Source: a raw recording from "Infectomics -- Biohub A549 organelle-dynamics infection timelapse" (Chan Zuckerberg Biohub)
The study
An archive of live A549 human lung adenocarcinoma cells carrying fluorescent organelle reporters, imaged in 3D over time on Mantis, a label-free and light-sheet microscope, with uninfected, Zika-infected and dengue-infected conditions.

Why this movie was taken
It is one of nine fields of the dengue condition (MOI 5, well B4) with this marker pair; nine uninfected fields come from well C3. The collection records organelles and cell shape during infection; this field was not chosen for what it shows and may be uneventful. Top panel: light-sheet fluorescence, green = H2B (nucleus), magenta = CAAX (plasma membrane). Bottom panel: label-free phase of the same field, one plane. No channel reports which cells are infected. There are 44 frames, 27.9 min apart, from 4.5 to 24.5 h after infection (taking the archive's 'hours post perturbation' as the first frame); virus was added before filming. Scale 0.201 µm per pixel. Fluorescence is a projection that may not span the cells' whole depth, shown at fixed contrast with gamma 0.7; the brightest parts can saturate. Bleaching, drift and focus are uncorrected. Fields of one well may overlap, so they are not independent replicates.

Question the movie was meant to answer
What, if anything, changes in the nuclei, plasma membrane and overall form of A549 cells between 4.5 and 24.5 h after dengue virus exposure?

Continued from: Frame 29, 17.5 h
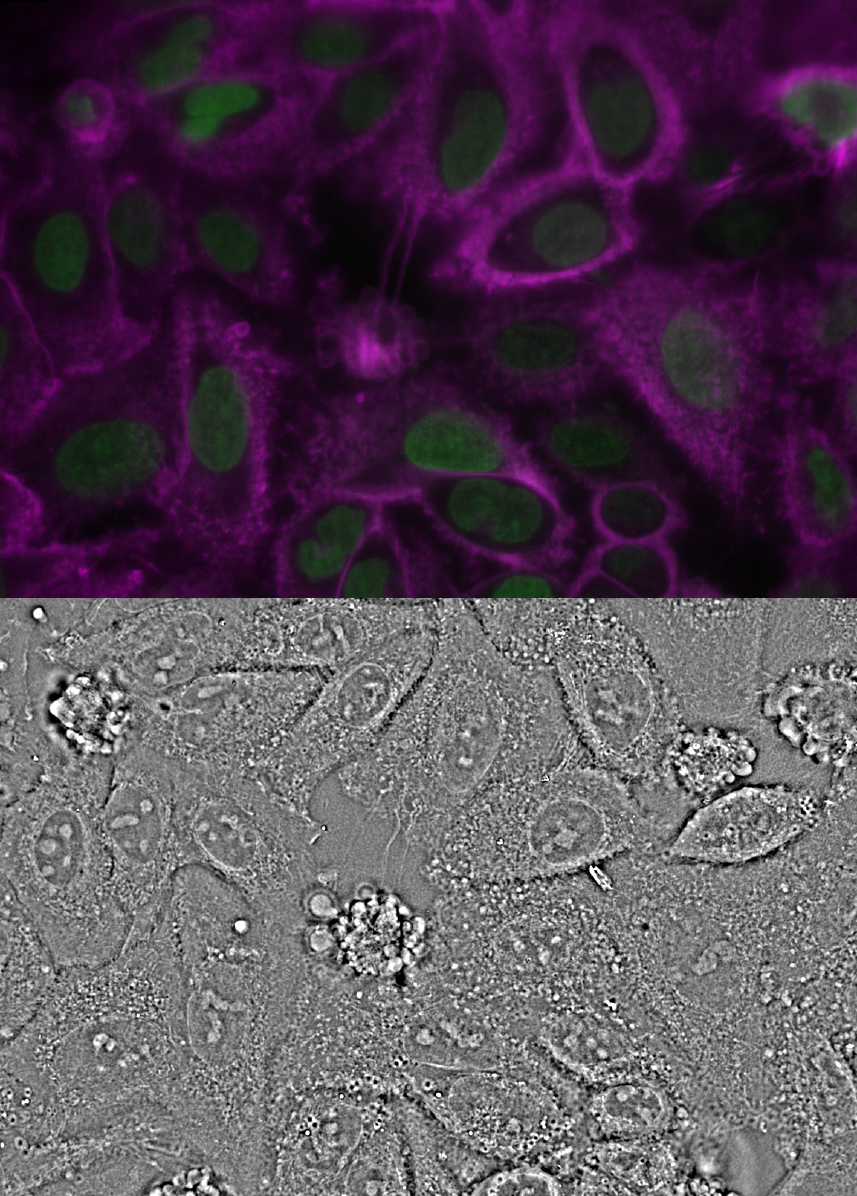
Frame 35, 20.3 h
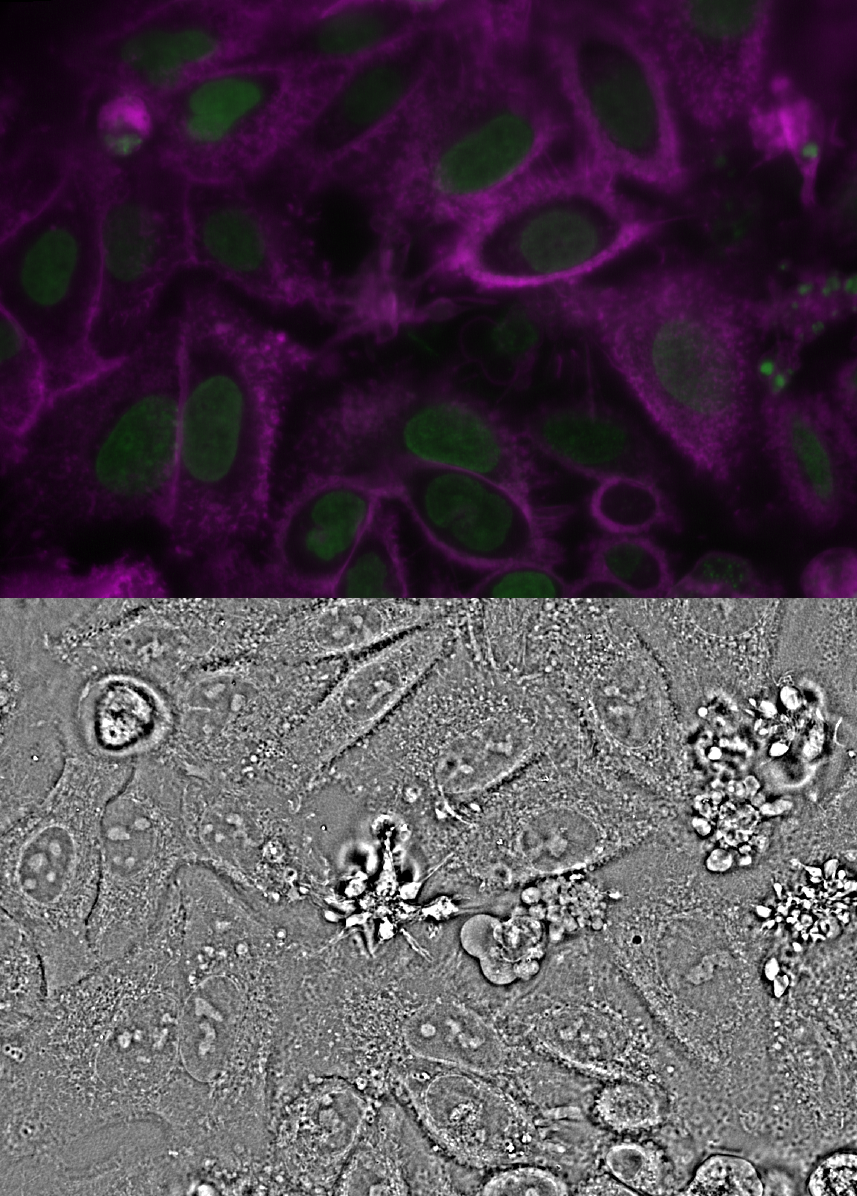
Death is spreading through the sheet, and the clearest nuclear evidence for apoptosis comes from a cell that divided only hours ago. The right-edge cell that was in mitosis at 13.8 h had re-spread; it is still flat at 18.5 h and retracts by 18.9 h. Its H2B then gathers into several compact, bright beads by 19.4–20.3 h, as when caspase-driven chromatin condensation breaks a nucleus apart. Having recently completed mitosis therefore did not protect it. The abnormal pair's spindle-shaped survivor keeps a nucleolated nucleus until 19.8 h and is blebbed with fragmented H2B by 20.3 h. Over the same half hour, a flat central cell collapses into granules and large, smooth blisters around a shrunken nucleus, so final loss of shape is fast.

Older corpses keep changing: the upper-middle knot of blebs becomes spiky, and the upper-left one rounds into a smooth sphere by 18.0 h, probably swelling as its membrane fails, and shows separate H2B beads from 18.9 h.

Many neighbours keep smooth, nucleolated nuclei. Uninfected fields keep nearly all their cells over these hours, so a dengue contribution gains weight over light or time in culture alone, but infected cells are not identified and a difference between wells is not excluded.

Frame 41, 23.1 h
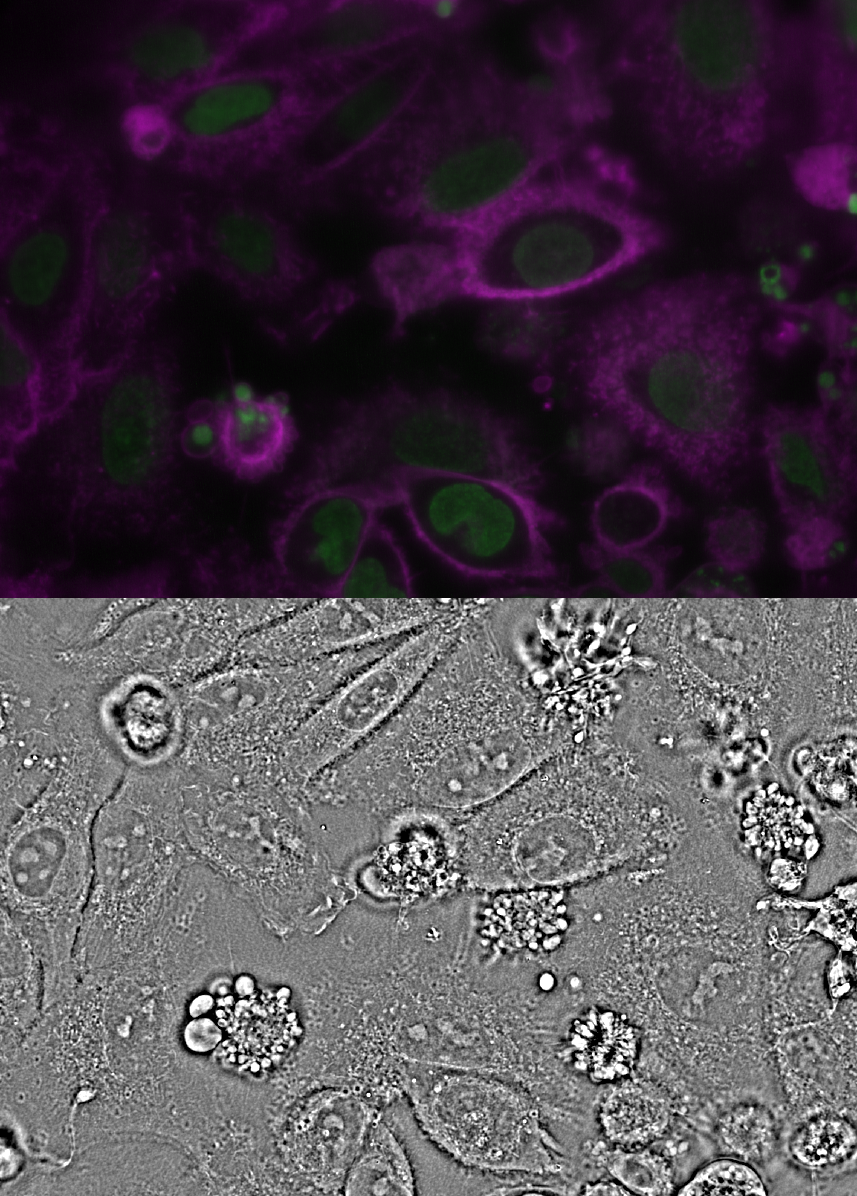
Apoptosis now outpaces replacement: three more spread cells collapse and I see no new mitosis. An upper-right cell, flat at 20.3 h, is blebbed by 20.8 h. The right-hand cell of the lower-left pair is flat at 20.8 h, contracts off its retraction fibres by 21.2 h and is a blebbed ball by 21.7 h; its H2B separates into compact beads by 22.2 h, some in blebs. This order, shape loss before nuclear breakup, fits apoptosis: in other cells, caspase-cleaved ROCK1 drives the forceful contraction and blebbing (PMC8087448). A third cell, below centre, becomes a spiky remnant between 21.2 and 21.7 h, with its H2B drawn into a compact knot.

In the older right-edge corpse, some H2B beads become hollow rings by 22.2 h, probably chromatin pushed against the rim of swelling fragments. The spiky upper-middle corpse rounds off at about 21.2 h and shows small H2B clumps, so its chromatin broke up too.

The adjoining left cell of that pair stays flat, so death does not simply pass to every neighbour. One lower survivor's nucleus becomes more deeply indented, cause unknown. Uninfected fields lose only an occasional cell in these hours, so dengue is now a better explanation for the clustering than light alone, though not a proven one.

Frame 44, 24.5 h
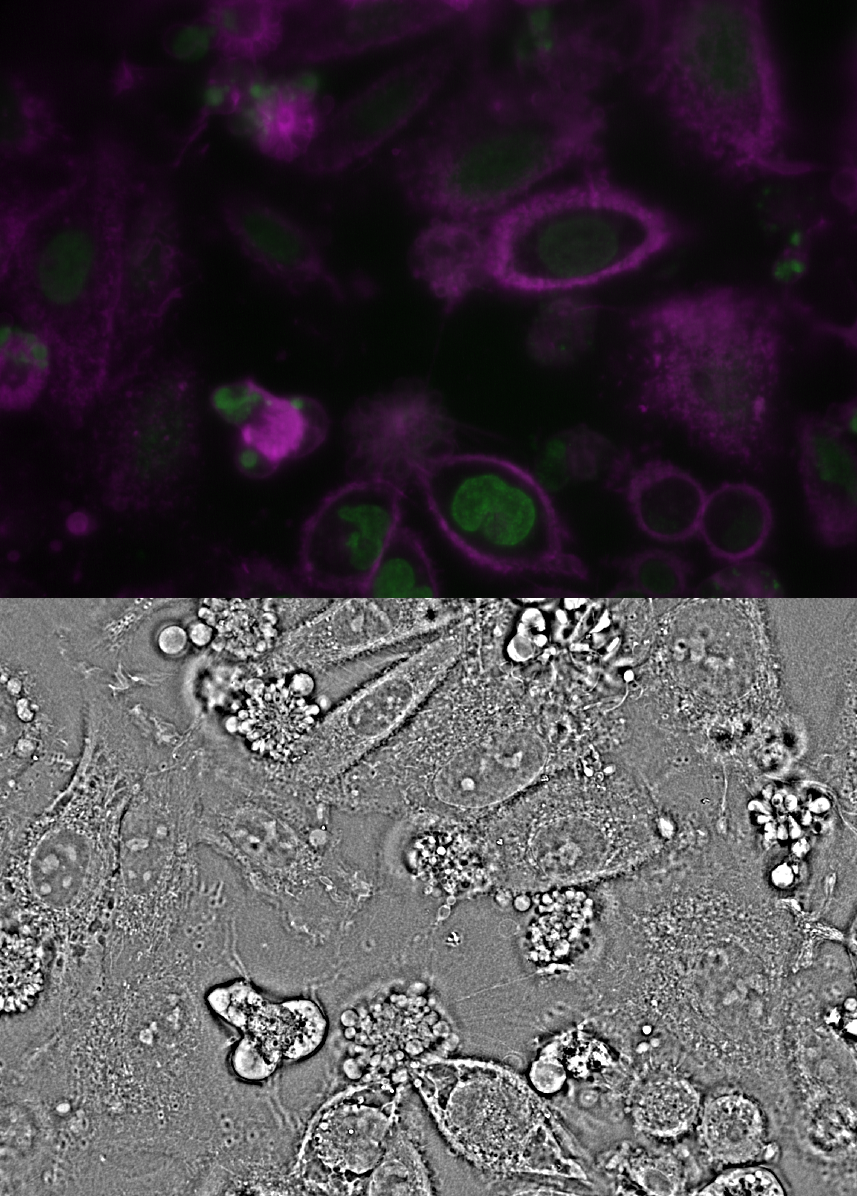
Death accelerates at the end: at least four more spread cells collapse, and I see no mitosis. An upper-left cell with a smooth nucleus at 23.1 h is blebbed around compact H2B by 23.6 h and holds separate beads by 24.0 h, so shape loss and apoptotic nuclear breakup follow within an hour. A left-edge cell collapses by 24.0 h; a top-left cell and the flat cell above the indented nucleus follow by 24.5 h.

The lower-left corpse's many small blebs give way to a few large blisters, some containing H2B, probably as failing membrane lets water in (secondary necrosis). The adjoining lower survivors show clear vacuole-like spaces from 24.0 h, suggesting stress. They keep their outlines and unfragmented nuclei, although the left one's H2B is narrower and more ragged than an hour before.

The large right-hand cell remains flat with nucleoli in phase, so its fading H2B is probably focus or bleaching; uninfected fields fade too. Over 20 h the sheet goes from dividing to dying, whereas uninfected fields remain mostly spread at 24.5 h and one still contains mitotic cells. That contrast favours an effect of dengue exposure, without showing which cells are infected.

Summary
These A549 cells form a motile sheet that replaces cells by division while cortical actomyosin and adhesion hold each cell spread. From 4.5 to 11.9 h the sheet mostly renews itself: cells round up, segregate chromatin and re-spread, as near the top at 4.5–5.4 h, at the lower edge at 6.8–7.8 h and at upper left at 10.5–11.9 h. A cell with a three-lobed nucleus also divides at 10.5–11.5 h. Two cells at the right, rounded with lobed chromatin at 4.5 h, slowly rebuild nuclei but never fully spread, and die by 17.5 and 20.3 h. The first spread cell to fail starts blebbing at about 12.9 h and collapses by 17.1 h. Divisions continue at 13.8–14.7 h, and the last clear one is at 15.7–16.1 h. Deaths cluster from 15.7 h and accelerate, to at least fourteen cells. Several lose adhesion and bleb before their H2B gathers into compact beads, which supports apoptosis, probably driven by caspases and actomyosin contraction. Some corpses later swell into large blisters, probably secondary necrosis. By 24.5 h bare substrate separates corpses from flat survivors that keep nuclei and nucleoli.

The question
The movie answers it partly. The sheet goes from mostly spread, dividing cells (4.5, 7.8, 11.9 h) to widespread death (20.3, 24.5 h). CAAX changes from continuous contacts to blebs and remnants; nuclei in dying cells shrink and fragment, while many survivors keep smooth nuclei. General fading of both markers also occurs without virus, so it is not evidence of lost chromatin or membrane. Two other dengue fields from this well show the same late run of blebbed corpses. Three uninfected fields, filmed with the same schedule, stay mostly spread, lose only an occasional cell, and one still has mitotic cells at 18.9 and 24.5 h. Light and time in culture alone therefore explain the deaths poorly, and dengue exposure becomes the likelier cause. It is not proven: there is one well per condition, cell densities differ, and no marker identifies infected cells. In another A549 study at MOI 2, caspase-3 cleavage was seen at 48 h and death at 24 h was about 7–15% (PMC7766445), so deaths here are early for dengue; strain, dose and added imaging stress could all contribute.

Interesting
1. The upper-middle cell carries a rim of blebs for about 4 h before collapsing, whereas others go from flat to blebbed within half an hour. Two uninfected daughters keep a similar rim from 19.8 to 24.5 h and stay spread. A bleb rim may thus be a reversible stress state, not commitment to death. The timing is clear, the meaning uncertain. A caspase-3/7 reporter with a membrane-impermeant dye would test it.

2. A right-edge cell divides at 13.8–14.7 h, re-spreads, then dies with beaded H2B from 18.9 h. Dengue-exposed cells may therefore keep cycling until shortly before death. The tracking is good, but it is one edge cell of unknown infection status. Lineage tracking followed by dengue NS3 staining, in both conditions, would test it.

3. Lower survivors gain vacuole-like spaces by 24.0–24.5 h, and one has an indented nucleus. Swollen ER or endosomes from infection is a guess; general stress fits equally. ER and endosome reporters, followed by dengue NS3 or dsRNA staining of these cells and uninfected controls, would test it.

